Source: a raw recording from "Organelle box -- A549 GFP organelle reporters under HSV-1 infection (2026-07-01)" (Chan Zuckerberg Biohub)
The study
Live A549 human lung adenocarcinoma cells, each well carrying one GFP-tagged organelle marker, were left uninfected or given mCherry-tagged herpes simplex virus 1 (HSV-1) at MOI 3 and imaged on a spinning-disk confocal every 3 h.

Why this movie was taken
It is one of 16 infected fields from well B3 with this marker; 9 uninfected fields come from well A3. It was not chosen for what it shows, and fields of one well may overlap and are not independent replicates. Four panels show the same field: top left, GFP-tagged SLC3A2 (plasma membrane marker), the archive's maximum projection, which may not span the whole cell depth; top right, label-free phase, one plane; bottom left, the virus's mCherry, which fills infected cells, one plane; bottom right, Hoechst (DNA), one plane. Seven frames, at 0, 3, 6, 9, 12, 15 and 18 h after virus was added; 0.351 µm per pixel. Cells can move, divide or detach unseen between frames. Contrast is fixed, with fluorescence at gamma 0.7, and the brightest parts can saturate. Bleaching, drift and focus are not corrected.

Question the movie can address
What, if anything, changes in the plasma membrane marker, cell shape, viral mCherry and DNA stain over 18 h after virus is added, and when?

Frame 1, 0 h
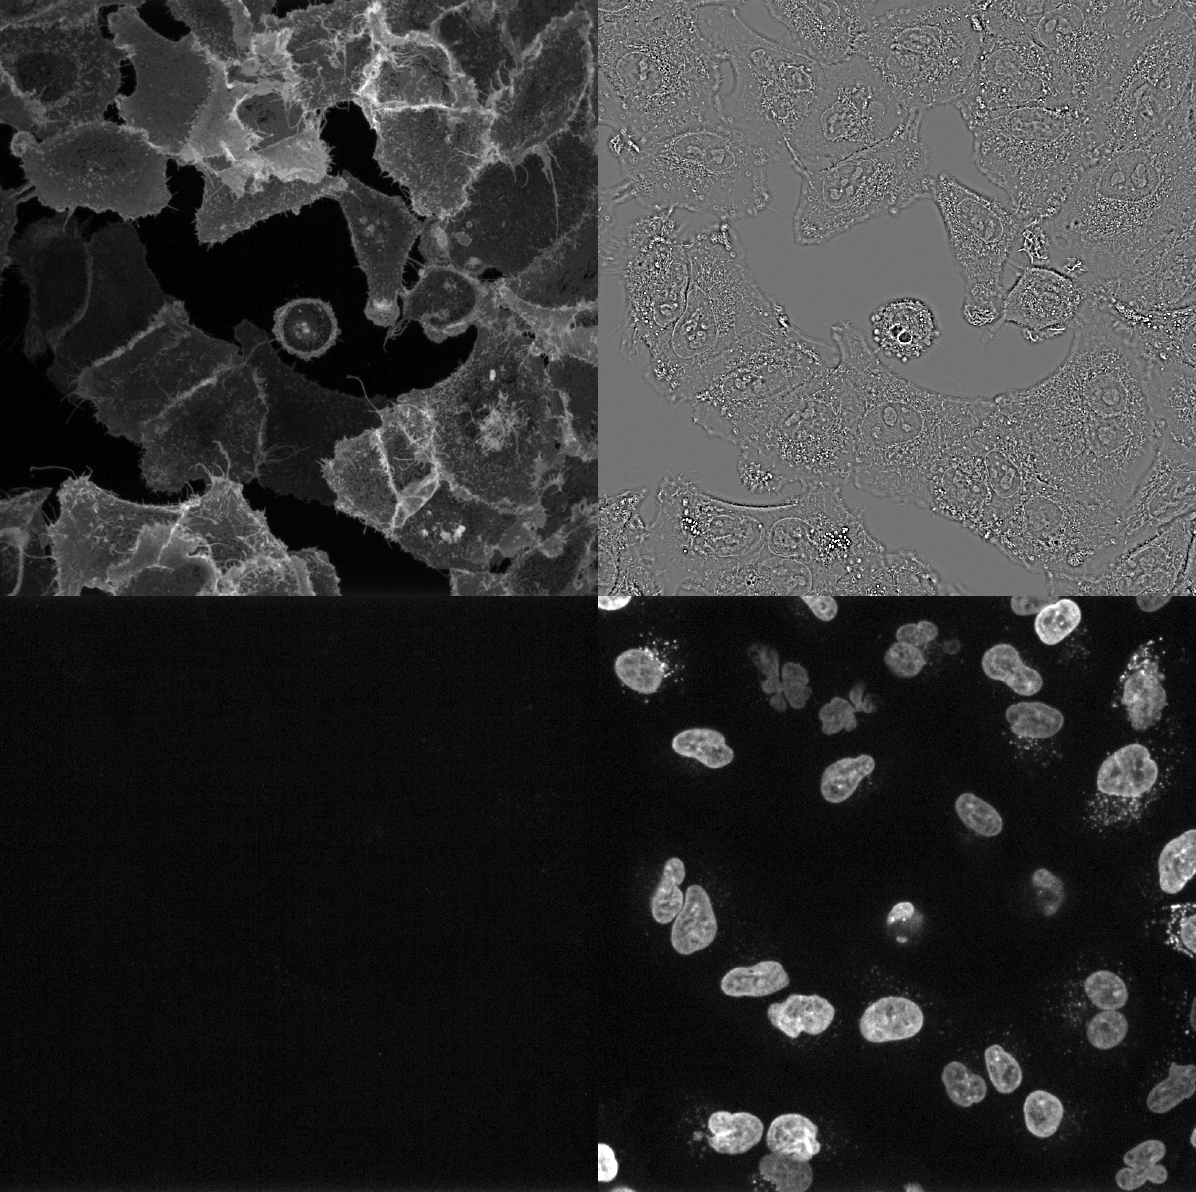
These are A549 lung carcinoma cells, an adherent epithelial line, just as HSV-1 has been added. SLC3A2 (CD98hc) is a single-pass glycoprotein that partners amino-acid transporters such as LAT1 and binds integrin β subunits, so its GFP tag outlines the cell surface and the secretory and endocytic membranes that supply and recycle it. From other work, HSV-1 fuses with the plasma membrane or endosomes, sends capsids along microtubules to the nucleus, and replicates its DNA there, displacing host chromatin and remodelling the cytoskeleton and membranes. The movie asks when such changes appear, with mCherry reporting viral gene expression.

The cells are still at baseline: no mCherry rises above background, as expected before viral genes are expressed. Most cells are flat and spread in a broken sheet around open gaps, with SLC3A2 on fine filopodia or retraction fibres and strongest where neighbouring membranes meet or overlap. Its level varies widely between cells. A large binucleate cell carries a bright tuft of tangled thin processes over its centre, most likely microvilli or folds of the upper surface, while the rounded cell in the central gap holds compact bright spots, probably Golgi or endosomes. Nuclei are mostly smooth ovals with textured chromatin, though some are lobed or paired. That isolated, rounded cell has large vacuoles, surface blebs and compact, bright DNA, and is probably stressed or dying, too early to blame on the virus. Hoechst-positive specks around some nuclei are of uncertain origin.

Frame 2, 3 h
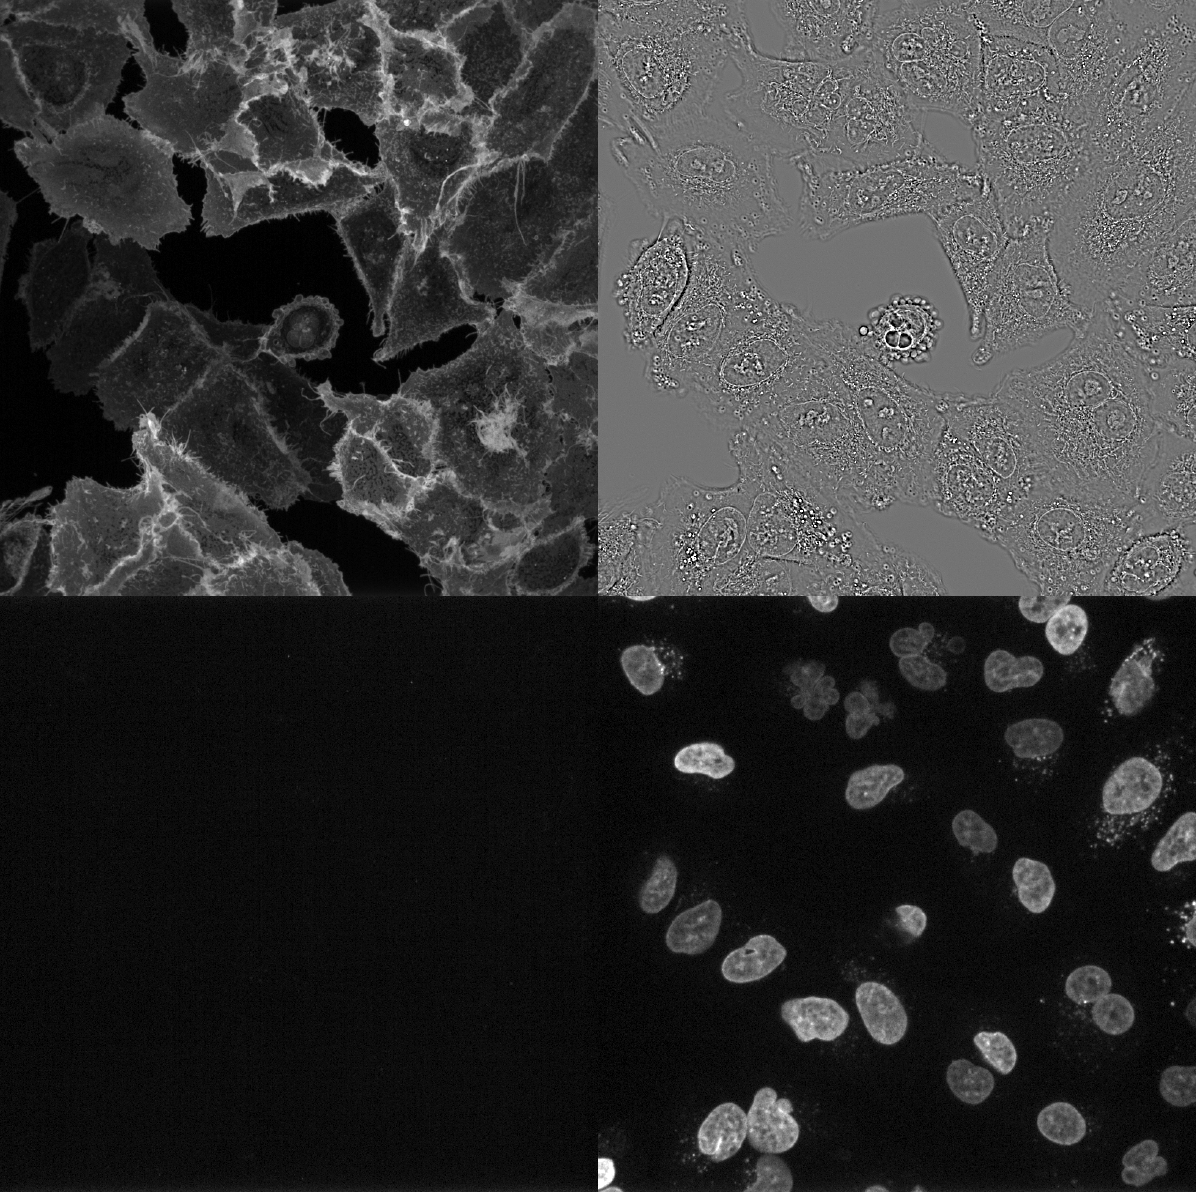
The cells are still behaving as a motile epithelial sheet, with no sign yet that infection has taken hold. mCherry stays at background, so the reporter has not accumulated to a detectable level. That does not rule out entry: in other work, HSV-1 reaches the nucleus and starts immediate-early transcription within the first few hours, and a fluorescent protein must also be made and mature.

Cells beside the central gap have shifted and spread, and cells cover slightly more of the field than at 0 h, as they do over the same 3 h in uninfected fields. One that was compact is now a flat, angular cell with a larger, well-defined nucleus, and cells at the lower left have advanced toward their neighbours, narrowing the space between. This is probably ordinary actin- and integrin-driven migration. SLC3A2 still marks edges, contacts and fine protrusions, and the large binucleate cell keeps its tuft of surface processes. Nuclei retain textured chromatin and nucleolar gaps, without clear marginalisation.

The isolated round cell keeps its vacuoles and surface blebs, but its DNA has become larger and less condensed, still pressed to one side. That suits a stressed cell more than one completing apoptosis; the cause is unknown.

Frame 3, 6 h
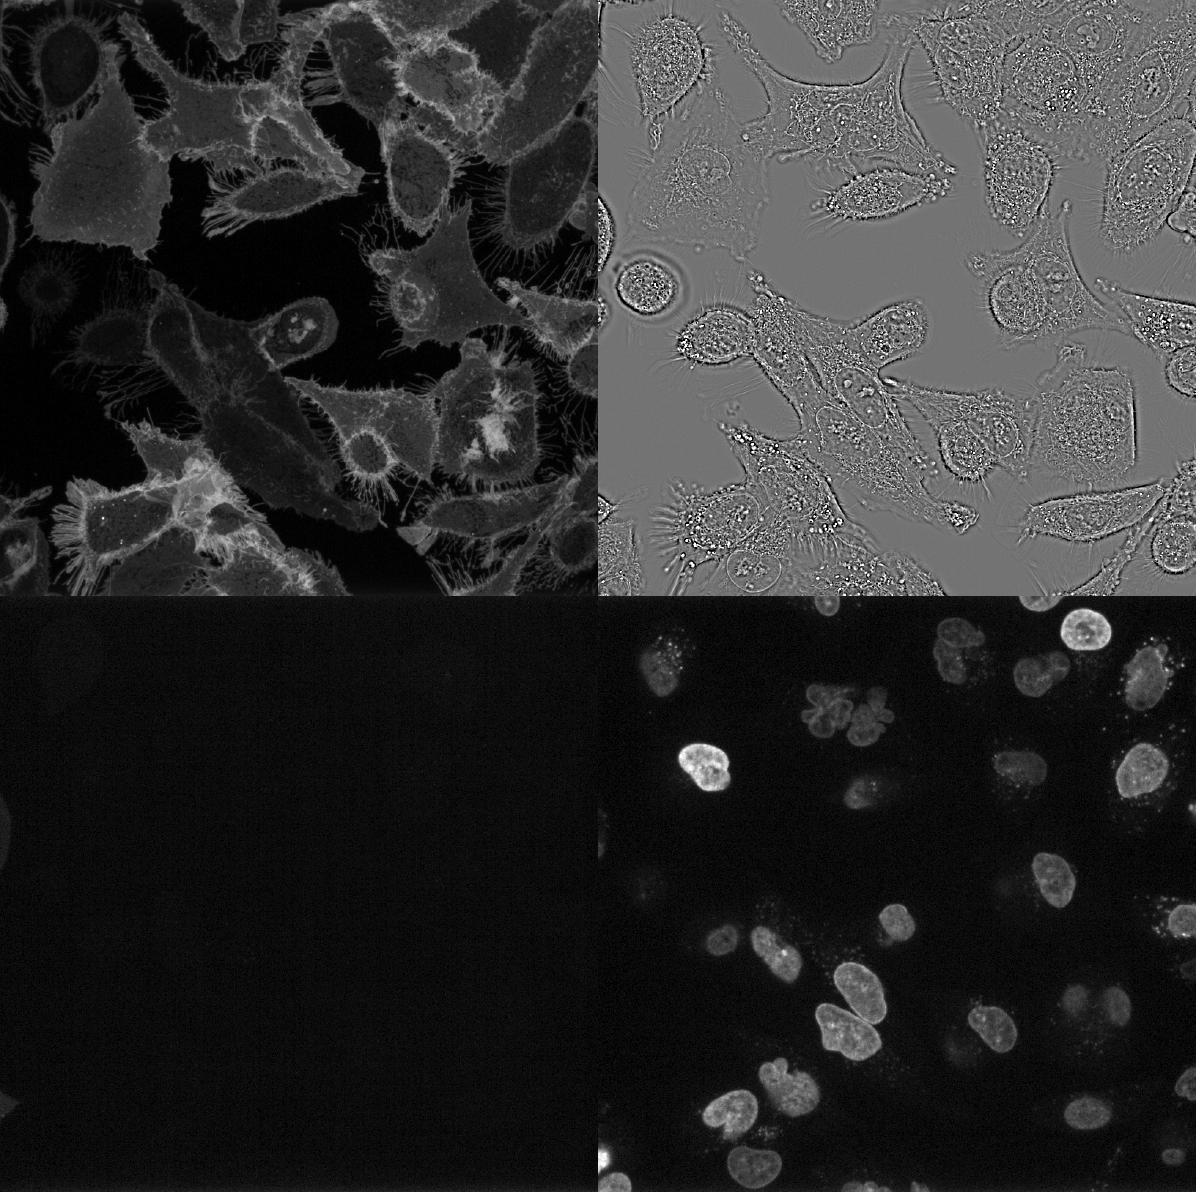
The cells are now pulling in and losing their spread attachments, the first field-wide change. The sheet has broken into angular, spindle-shaped or rounded cells, and gaps have widened: cells cover about 74% of the field, down from 85% at 3 h. Uninfected fields do the opposite over this interval, spreading into their gaps, and the other infected fields examined also contract, so this is not the normal course of the culture; one well of each kind still leaves a well effect possible. SLC3A2 outlines dense fringes of thin processes around the shrunken bodies, most likely retraction fibres left where adhesions held while the edge withdrew. The binucleate cell has contracted too, keeping its tuft of SLC3A2-rich surface processes.

Faint mCherry has appeared in a few cells, mainly at the left edge and in a contracted cell at the upper left, so viral expression is becoming detectable. Most retracting cells still lack visible signal. In other work, HSV-1 remodels F-actin (PMC13431605), and such changes could precede enough mature mCherry to see.

Several nuclei look dimmer and blurred, probably because rounding lifts them from the Hoechst plane. Chromatin marginalisation is not clear. The smooth oval cell in the central gap, probably the earlier blebbing one, has partly re-spread, which argues against it having been dying.

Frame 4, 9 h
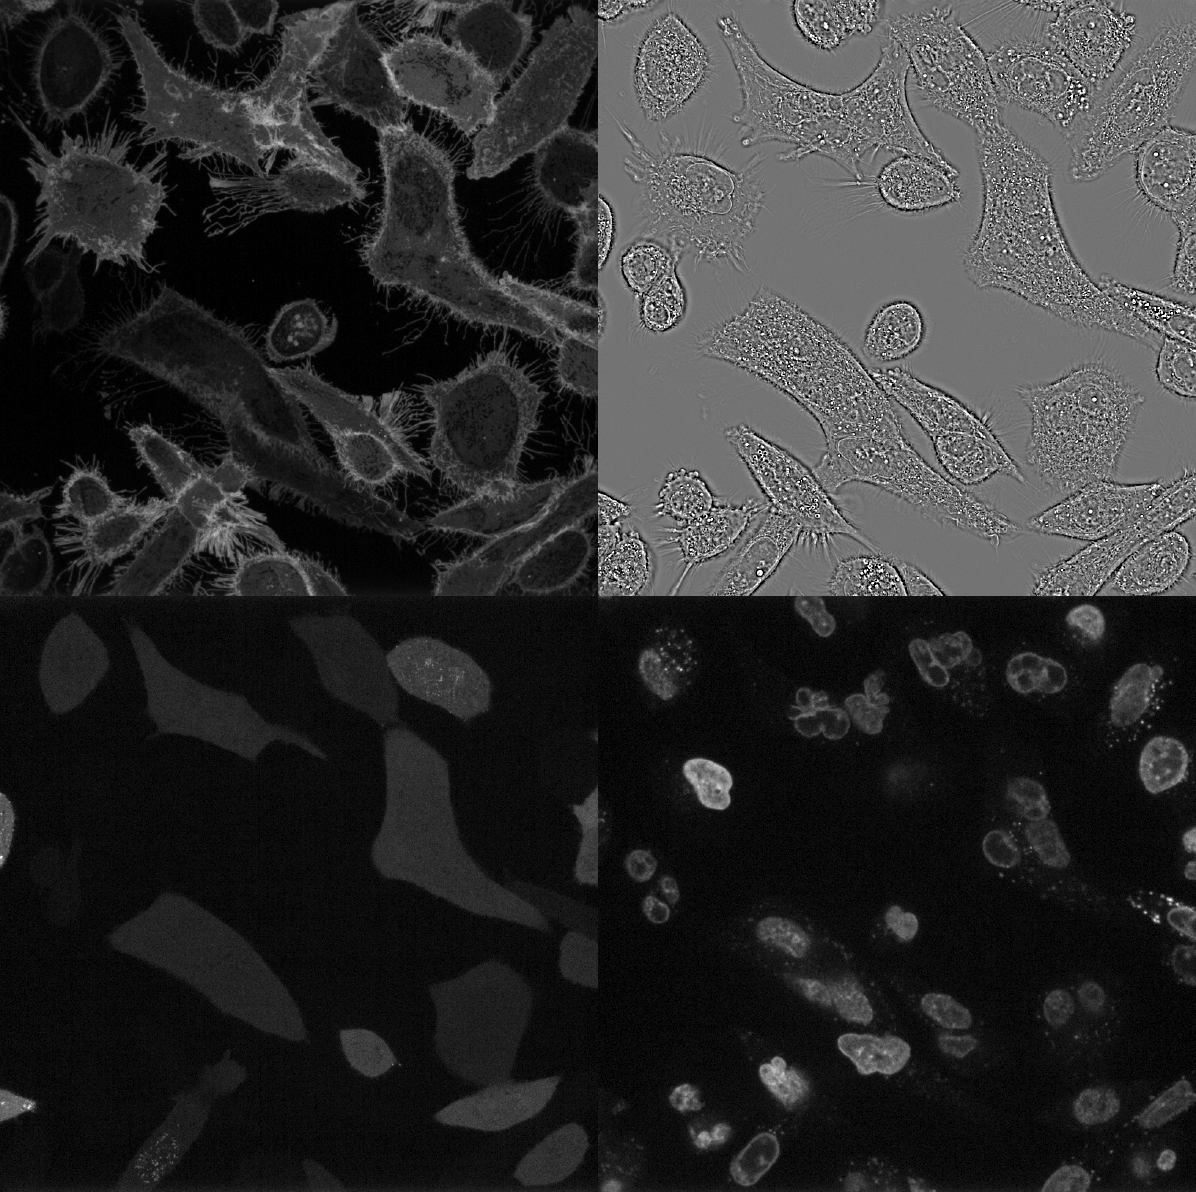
Infection has moved into broad viral expression with nuclear remodelling. mCherry now fills about two-fifths of the cell area at very different levels, strongest in several compact spindle cells, suggesting unsynchronised infection or differing yields. Several nuclei, clearest in the upper cells, have hollowed into dark compartments with Hoechst-stained rims and septa. Their crisp edges argue against focus loss alone; in other work, HSV-1 replication compartments enlarge as host chromatin is pushed to the nuclear periphery (PMC6832731).

Neighbouring cells have probably fused. To the right of the central gap, three separately outlined cells at 6 h, one of them well apart, are now one body with a single SLC3A2 outline, three nuclei together and nearly equal mCherry throughout. To the left of the gap, the SLC3A2 seams between dim cells have gone, leaving a long body with even mCherry and about three nuclei. In other work, HSV-1 fuses cells through gB, gD and gH/gL (PMC10144430); the moment of merging was not caught.

The binucleate cell has gained mCherry and lost its SLC3A2 tuft, so its upper surface has smoothed or been remodelled. The oval cell in the gap keeps its internal SLC3A2 spots and shows no clear mCherry. The broad cell at the upper left retracted into a spiky star without visible mCherry, so retraction does not require detectable reporter. At the left edge one round cell has given way to a touching pair, by division or a neighbour moving in.

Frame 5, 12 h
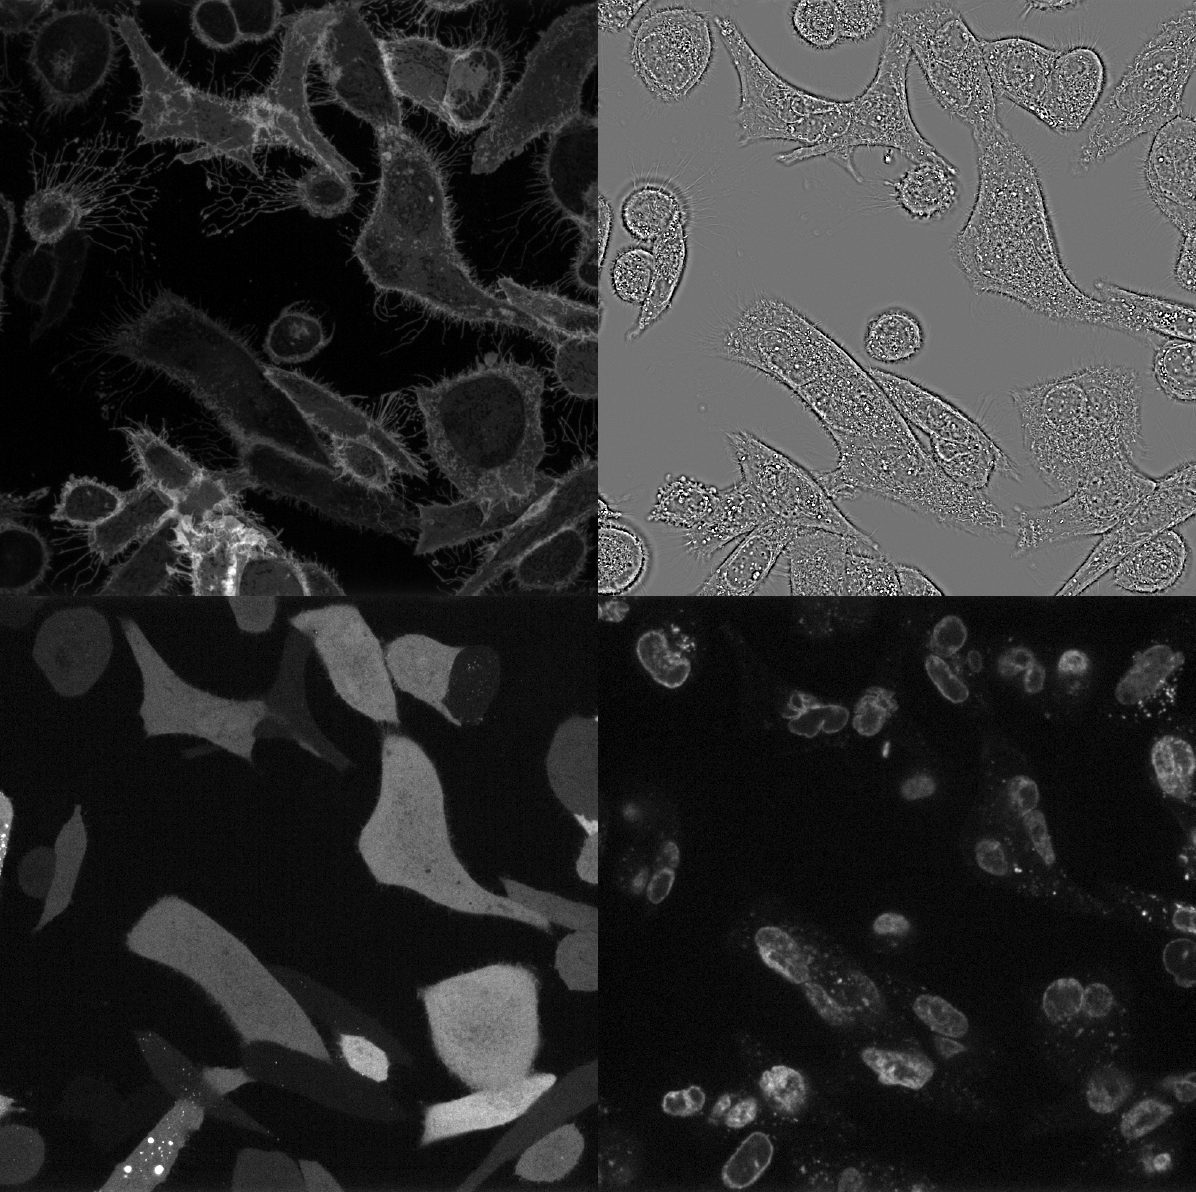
Infected cells are now making viral proteins at a high rate: mCherry has risen about two- to tenfold in the cells that had it at 9 h, and dim signal has appeared in others, such as the thin cell near the top, so about two-thirds of the cell area is now positive. The broad binucleate cell at lower right went from among the dimmest positive cells to among the brightest in 3 h, roughly a tenfold rise, suggesting expression starts or accelerates at different times in different cells. More nuclei, including the upper-left one, now have crisp Hoechst rims around darker interiors, consistent with spreading replication compartments.

Rounding does not track mCherry. The spiky star cell has collapsed to a ball on long retraction fibres with no visible reporter, though it may sit above the mCherry plane, while several bright cells remain spread.

Both three-nucleus bodies beside the gap keep even mCherry and one continuous SLC3A2 outline each, which strengthens the fusion reading without proving it. Elsewhere, sharp mCherry steps between touching cells argue against shared cytoplasm: the angular upper-left cell is about five times brighter than its thin neighbour. SLC3A2 stays at cell edges, and the oval cell in the gap has rounded, still without mCherry.

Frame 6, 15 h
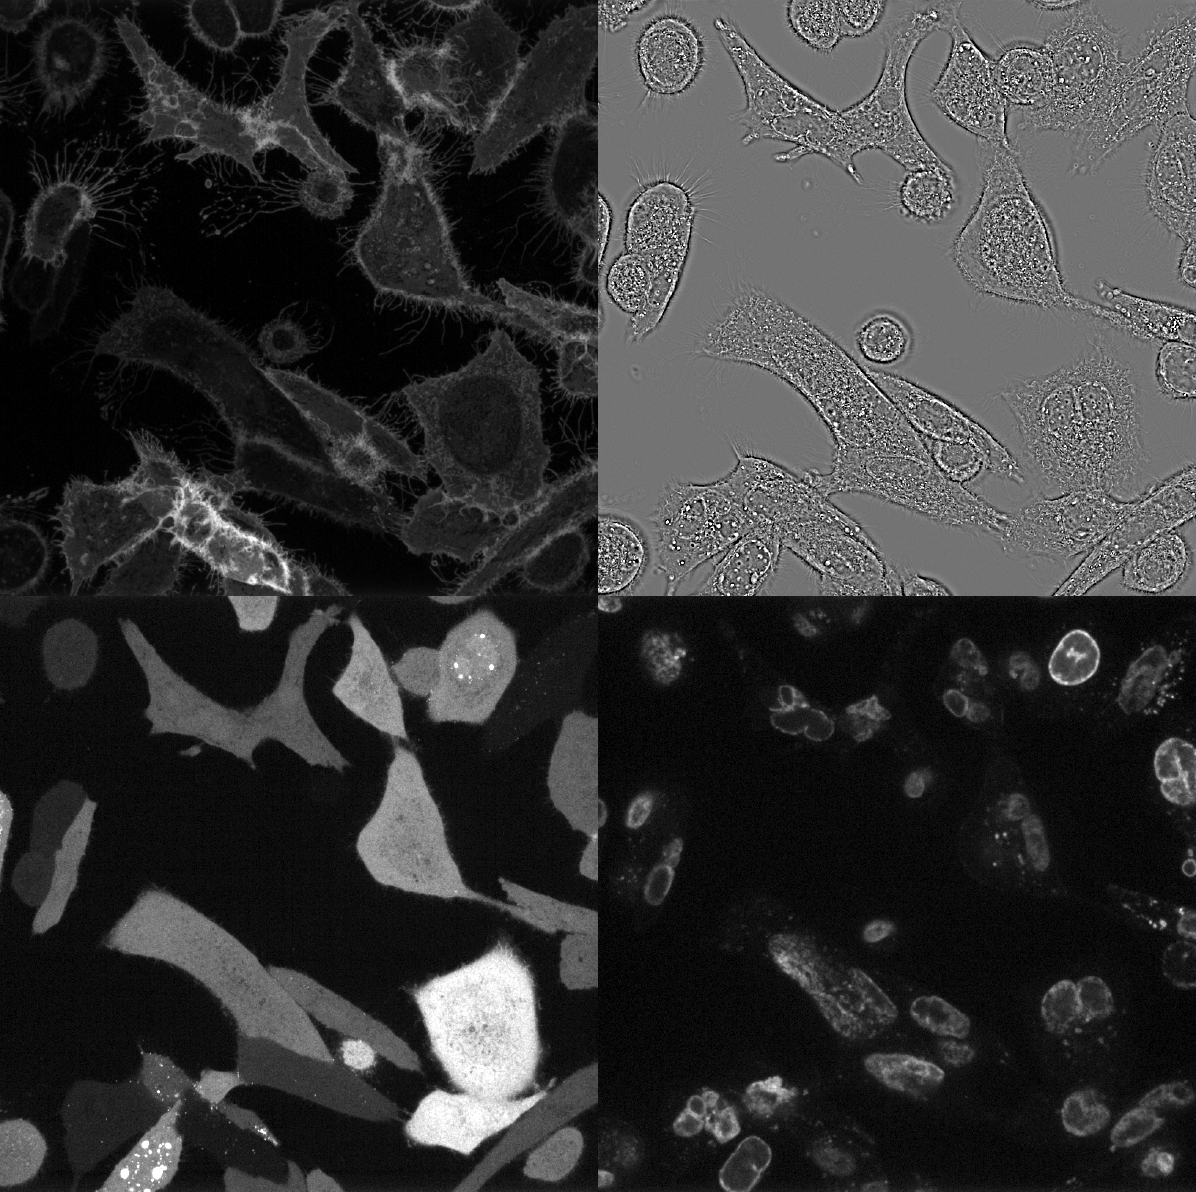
Viral expression keeps rising cell by cell, and late starters are catching up. The thin upper-left cell, about five times dimmer than its angular neighbour at 12 h, has risen about sixfold to a similar mCherry level, while the neighbour rose only slightly. Matching levels could mean cytoplasmic mixing, but the neighbour did not dim as sharing would predict and SLC3A2 still marks the junction, so independent synthesis is the simpler reading. At the upper right, a rounded cell that was dim at 12 h has flattened and brightened about tenfold; its nucleus now has a strong Hoechst rim around a central strand and holds mCherry foci. The broad lower-right cell begins to saturate, and the spindle beside the long central body has brightened strongly.

At the bottom left, two bodies with separate SLC3A2 outlines at 12 h have become one broad cell with a cluster of rimmed nuclear lobes and even, dim mCherry. That could be fusion, or re-spreading of incompletely separated halves, since both were equally dim before.

SLC3A2 now rims round compartments in the angular upper-left cell, probably vacuoles or membrane infoldings. The former star cell has become oval and shows dim mCherry, so its earlier negativity may have reflected late expression or the imaging plane. The round cell in the gap remains without clear mCherry and has lost its internal SLC3A2 spots.

